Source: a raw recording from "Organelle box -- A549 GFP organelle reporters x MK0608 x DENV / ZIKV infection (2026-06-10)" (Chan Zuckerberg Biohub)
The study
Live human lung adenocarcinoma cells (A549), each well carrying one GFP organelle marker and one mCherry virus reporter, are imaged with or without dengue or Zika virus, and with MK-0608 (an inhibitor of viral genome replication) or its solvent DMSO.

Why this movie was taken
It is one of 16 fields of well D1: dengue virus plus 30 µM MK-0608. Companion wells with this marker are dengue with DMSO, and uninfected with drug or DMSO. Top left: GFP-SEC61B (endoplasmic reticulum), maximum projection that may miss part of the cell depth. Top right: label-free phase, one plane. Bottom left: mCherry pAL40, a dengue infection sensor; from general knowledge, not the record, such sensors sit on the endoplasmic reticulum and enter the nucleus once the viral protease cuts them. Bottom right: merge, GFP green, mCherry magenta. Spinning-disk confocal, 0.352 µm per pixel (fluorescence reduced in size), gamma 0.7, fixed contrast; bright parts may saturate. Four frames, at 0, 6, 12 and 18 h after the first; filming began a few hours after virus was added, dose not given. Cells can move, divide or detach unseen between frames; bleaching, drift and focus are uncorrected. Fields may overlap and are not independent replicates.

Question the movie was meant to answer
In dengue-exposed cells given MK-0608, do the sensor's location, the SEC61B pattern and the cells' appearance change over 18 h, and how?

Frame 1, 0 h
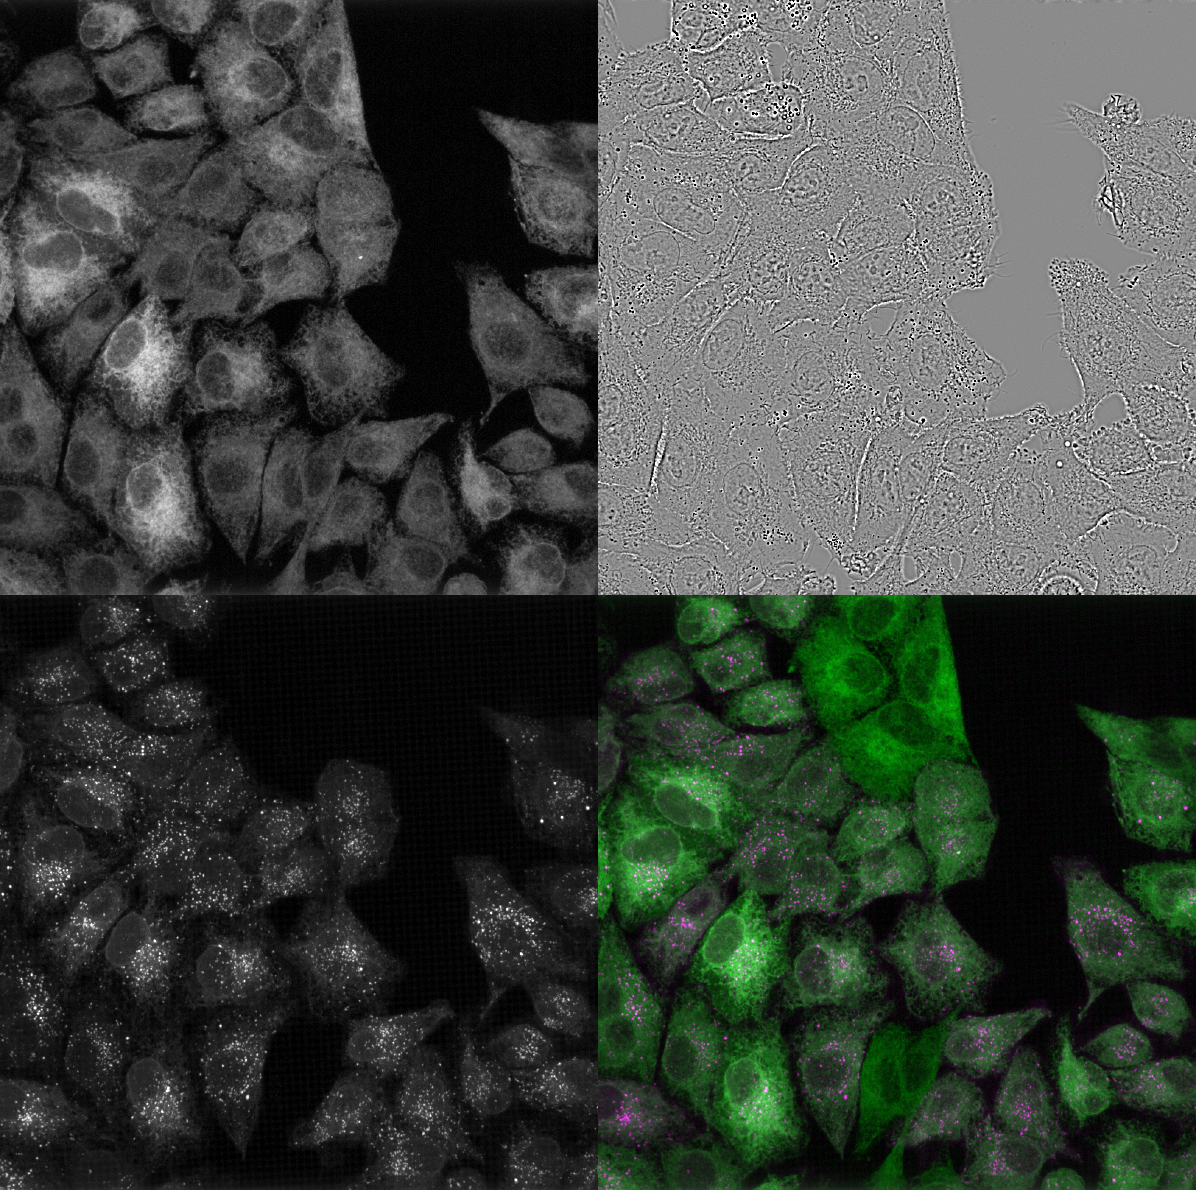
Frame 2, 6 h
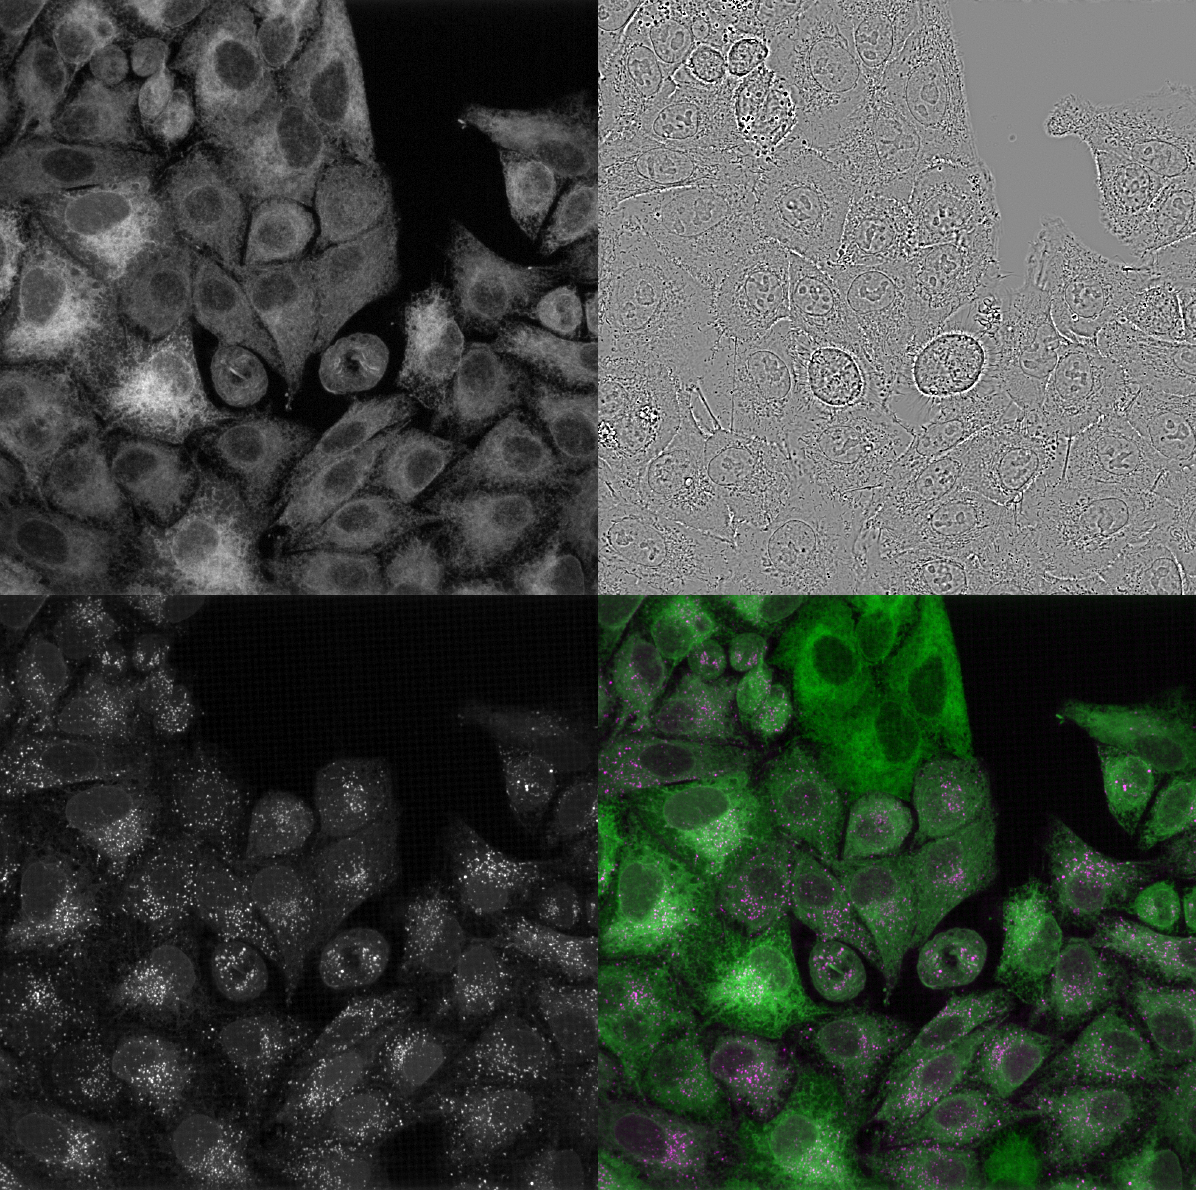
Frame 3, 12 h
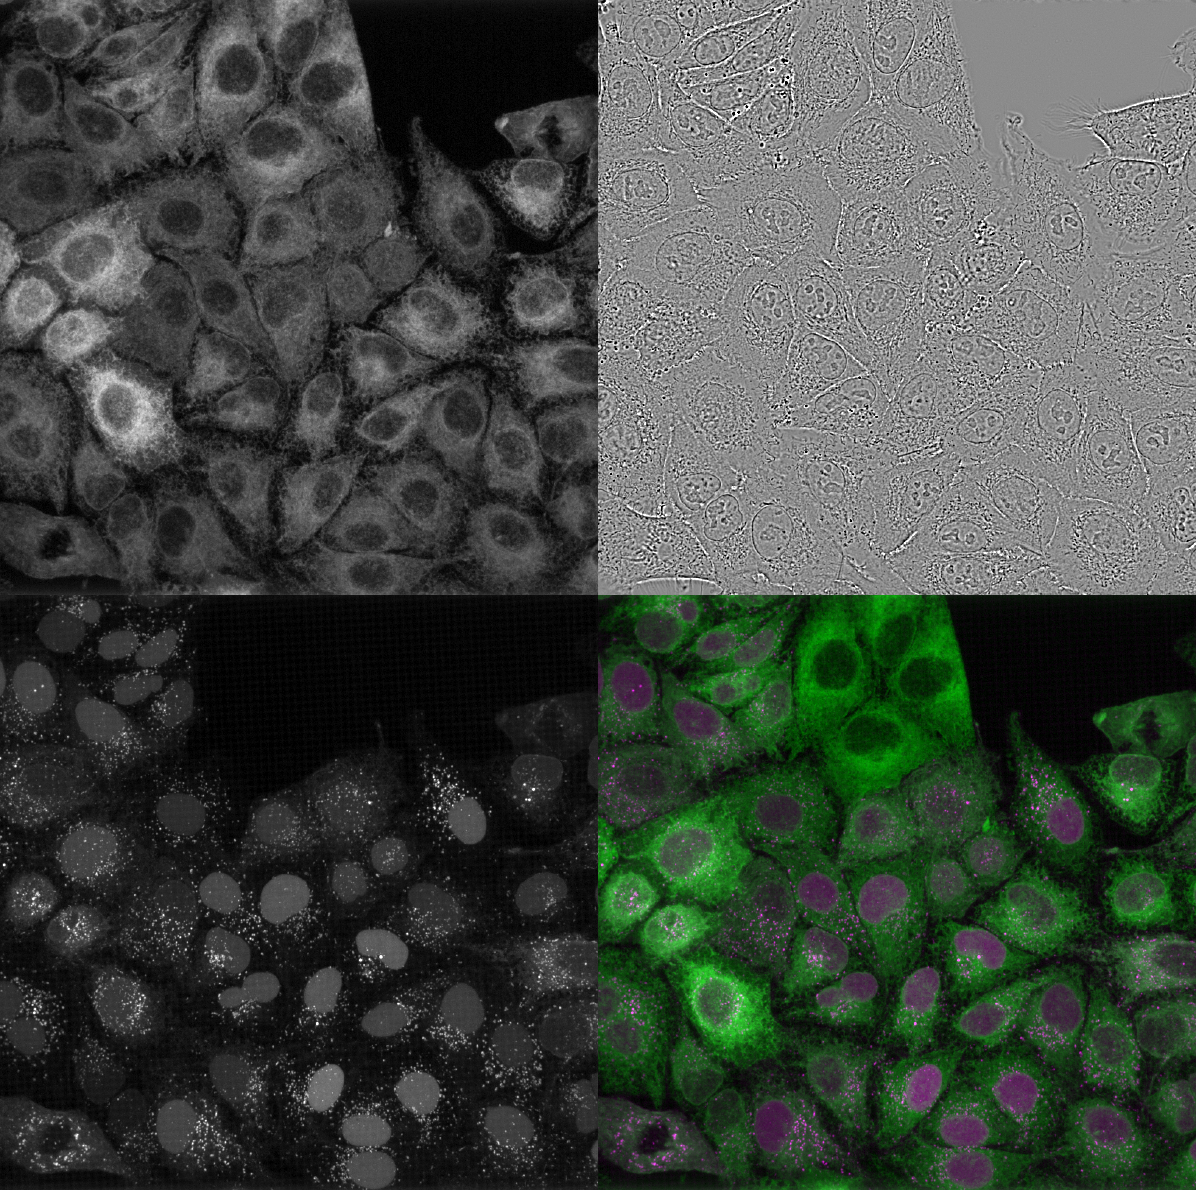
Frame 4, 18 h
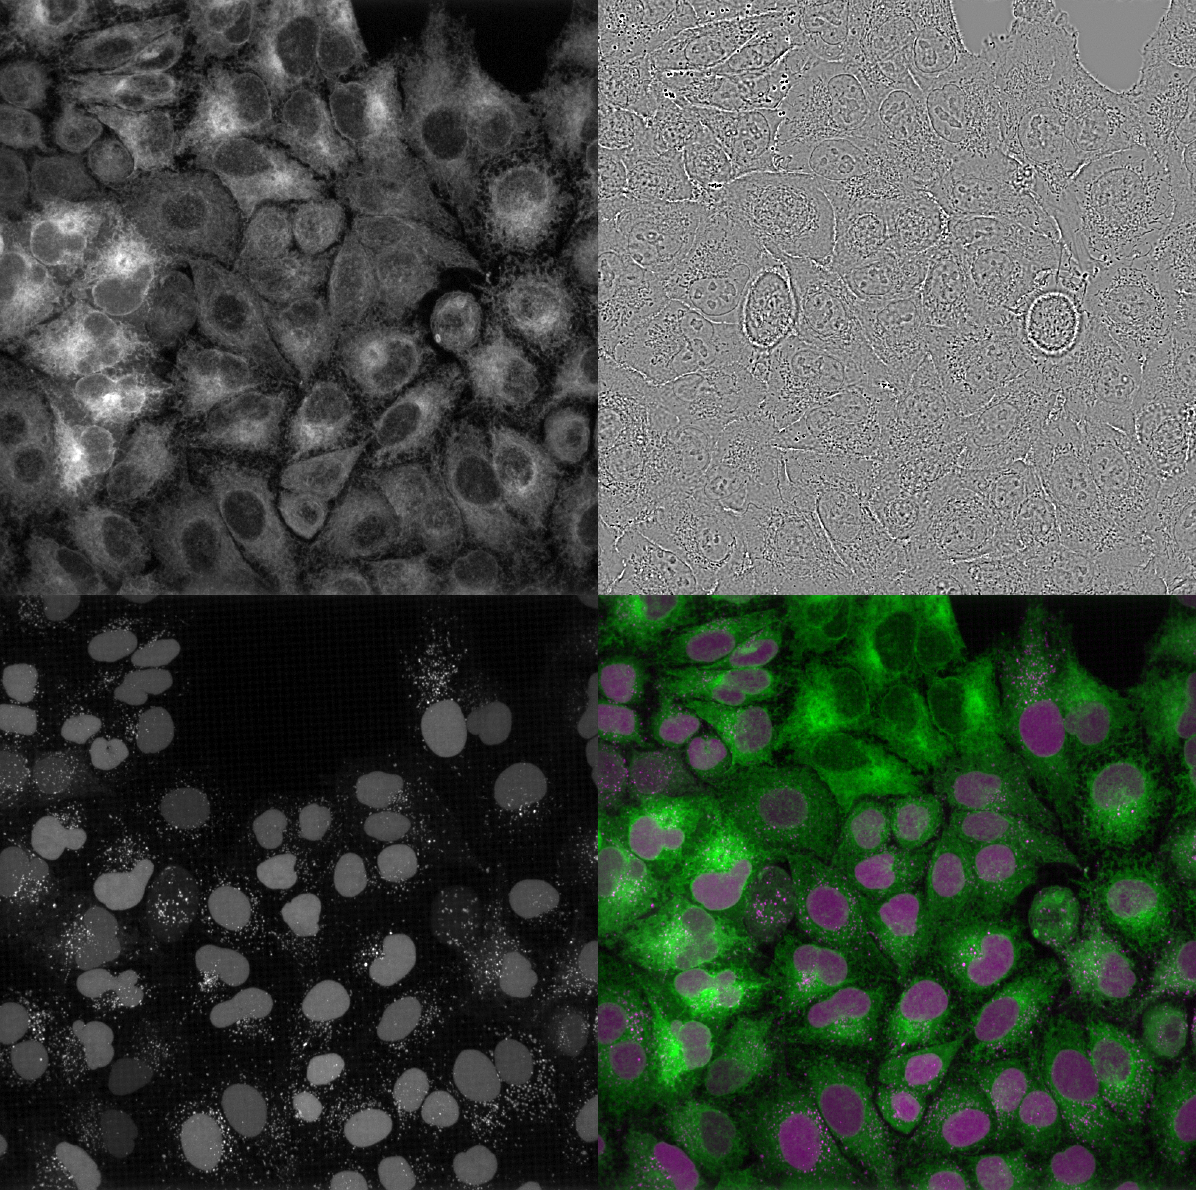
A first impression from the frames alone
The strongest ER masses and most lobed nuclei occur in the cells with most SEC61B, while dimmer cells have full nuclei and little ER mass. Seen: at 18 h the SEC61B-bright group has very dense juxtanuclear masses and multilobed nuclei. Several dimmer cells with equally or more strongly filled nuclei keep rounder nuclei and weaker patches. This partly separates sensor release from ER remodelling. Inference: cells rich in ER or in the tagged protein may be more permissive, or overexpressed GFP-SEC61B may exaggerate membrane stacking once virus is present. Fixed contrast and saturation could also make patches easier to see in bright cells.

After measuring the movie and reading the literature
Bright-ER cells' lobed nuclei: one local patch
In this one field about five neighbouring cells with the most ER label do have notched nuclei and very bright ER patches 18 hours into filming, but the link to nuclear shape disappears when that patch is left out, and five equally bright cells in three other infected fields have smooth nuclei; the cause was not tested.

Dengue virus rebuilds the endoplasmic reticulum (ER) into dense bodies beside the nucleus. The first reader noticed that in one drug-treated field the cells with most GFP-SEC61B have the densest bodies and most lobed nuclei at 18 h, and proposed that ER content or tag overexpression matters.

Not tested: individual tracking from starting level to outcome, viral load, untagged ER, and measured nuclear shape in uninfected cells (my method failed validation). Cause and mechanism therefore stay open.

Seen. At the left edge, 5 of 6 bright nuclear objects (about 5 cells) have solidity below 0.93, against 1 of 41 others, and that one is probably two merged nuclei. Absolute ER peaks are far brighter (689 vs 263) and more one-sided, but three of four brightness-normalised scores do not differ significantly. Nuclear sensor is similar (p=0.32), so sensor release and nuclear shape are uncoupled in this field, as the reader said.

Seen. The lobing rule rests on that patch. Rim SEC61B correlates with lobing across 47 objects (rho -0.37), not without the patch (rho -0.09). None of 3 other infected fields shows a significant link, and 0 of 5 equally bright cells there have solidity below 0.95. That null is limited by jagged outlines in two fields. An uninfected field also contains a bright patch with bilobed and notched nuclei (by eye).

Against my reading. The patch's nuclei were smooth at 12 h, so infection adds to the lobing. In 118 pooled drug-treated cells, patch included, level is weakly related to ER concentration (rho 0.21-0.28), and 3 of the 5 bright cells elsewhere have strong masses. Nuclear sensor rises with level in two of four fields. A weak effect of ER level on masses is therefore not excluded. An apparent reversal in the DMSO field was withdrawn as partly segmentation error.

Infection does matter for masses: tile contrast rose from 2.38 to 3.78 in dengue + DMSO and fell in both uninfected fields (one well per condition). Drug-treated fields gave 2.18-2.55.

Artefact check. The GFP maximum projection can brighten thick cells and lay ER over nuclei, which may inflate the mass half; saturation is negligible. Notches also appear in mCherry, so lobing is not only a GFP effect. Four frames hide divisions.

Inferred. The patch is probably a related group in a shared state, so it counts as about one observation.

Literature. PMC8699624 already describes juxtanuclear ER condensation with bean-shaped nuclei for Zika and similar dengue viroplasms; PMC10754076 and PMC9640912 show the ER changes live. What would be new, dependence on SEC61B level, is not supported here.

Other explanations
1. Overexpressed GFP-SEC61B exaggerates stacking in infected cells. For: two saturating masses in C1; the weak pooled D1 correlations. Against: rim vs p95/median +0.03 in C1; no saturated compact masses seen in bright uninfected cells. Untested without untagged ER. About 0.12.
2. ER-rich cells are more permissive. For: nuclear mCherry rises with rim level in D1_11 (rho 0.44, p=0.004) and C1 (0.37, p=0.007), which may equally be co-expression or thickness. Against: main field +0.08 (p=0.58), D1_6 -0.20 (p=0.29); at 12 h +0.07 (p=0.68). No viral-load measure. About 0.12.
3. Display contrast, projection or thickness makes patches look stronger in bright cells. The mass difference is mostly lost on normalisation. Lobing also shows in mCherry, so this cannot explain all of it. About 0.25 as a contributor to the mass half.
4. Recent division gives lobed nuclei: two small compact bright cells at 12 h. Four frames cannot test it. About 0.15 as a contributor.

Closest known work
Nearest: PMC8699624 (opened at passages). Zika, and more slowly dengue-2, condense ER into a toroidal or spherical juxtanuclear viroplasm, and in Zika the nucleus is 'typically distorted into a concave bean-like shape' beside it. Same: ER mass plus nuclear indentation. Differs: mostly fixed cells and Zika; no dependence on marker level in the passages read.
PMC10754076 (opened at passages): live ER clusters converging in perinuclear replication compartments, with density measures normalised to the whole cell. Mainly Zika; passages read do not sort cells by marker level.
PMC9640912 (opened at passages): dengue reporter FlavER; nuclear reporter signal correlates with rising perinuclear ER signal. Differs: across the cells of this field nuclear sensor level does not track mass or shape.
PMC2737311 (search result only): calnexin-induced organised smooth ER, background to the overexpression rival.
PMC13517270 (opened; the nuclear-shape words searched were not found).
Left as new: only the SEC61B-level dependence, which these data do not support.

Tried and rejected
- GFP-based polar outlines for uninfected nuclei failed validation against mCherry outlines (solidity rho 0.12); all their solidity and rim numbers were discarded. Control lobing is by eye only.
- First segmentation was contaminated by puncta and replaced. The replacement still splits or merges nuclei and follows diffuse mCherry in some cells of D1_6, D1_11 and C1.
- WITHDRAWN on recheck: the claim that dengue + DMSO reverses the trend. It rested on 6 of 16 dimmest-third vs 2 of 17 brightest-third objects below 0.93; two or three of the least solid dim outlines there are diffuse or merged, so only 'no link seen' is kept.
- WITHDRAWN: a dimmer cell with solidity 0.85 in the main field as a counter-example; it is probably two merged nuclei.
- Nuclear-area GFP as a level measure was set aside as confounded by folds and overlying ER; its values are reported above.
- The tile score is negatively related to local level in all six fields, infected or not (rho -0.20 to -0.56 at 18 h), partly built in by the ratio, so it is used for comparing conditions, not for testing brightness.
- Sensor-negative SEC61B cells at the top of the main field gain ER patches by 18 h with mostly oval nuclei (by eye).

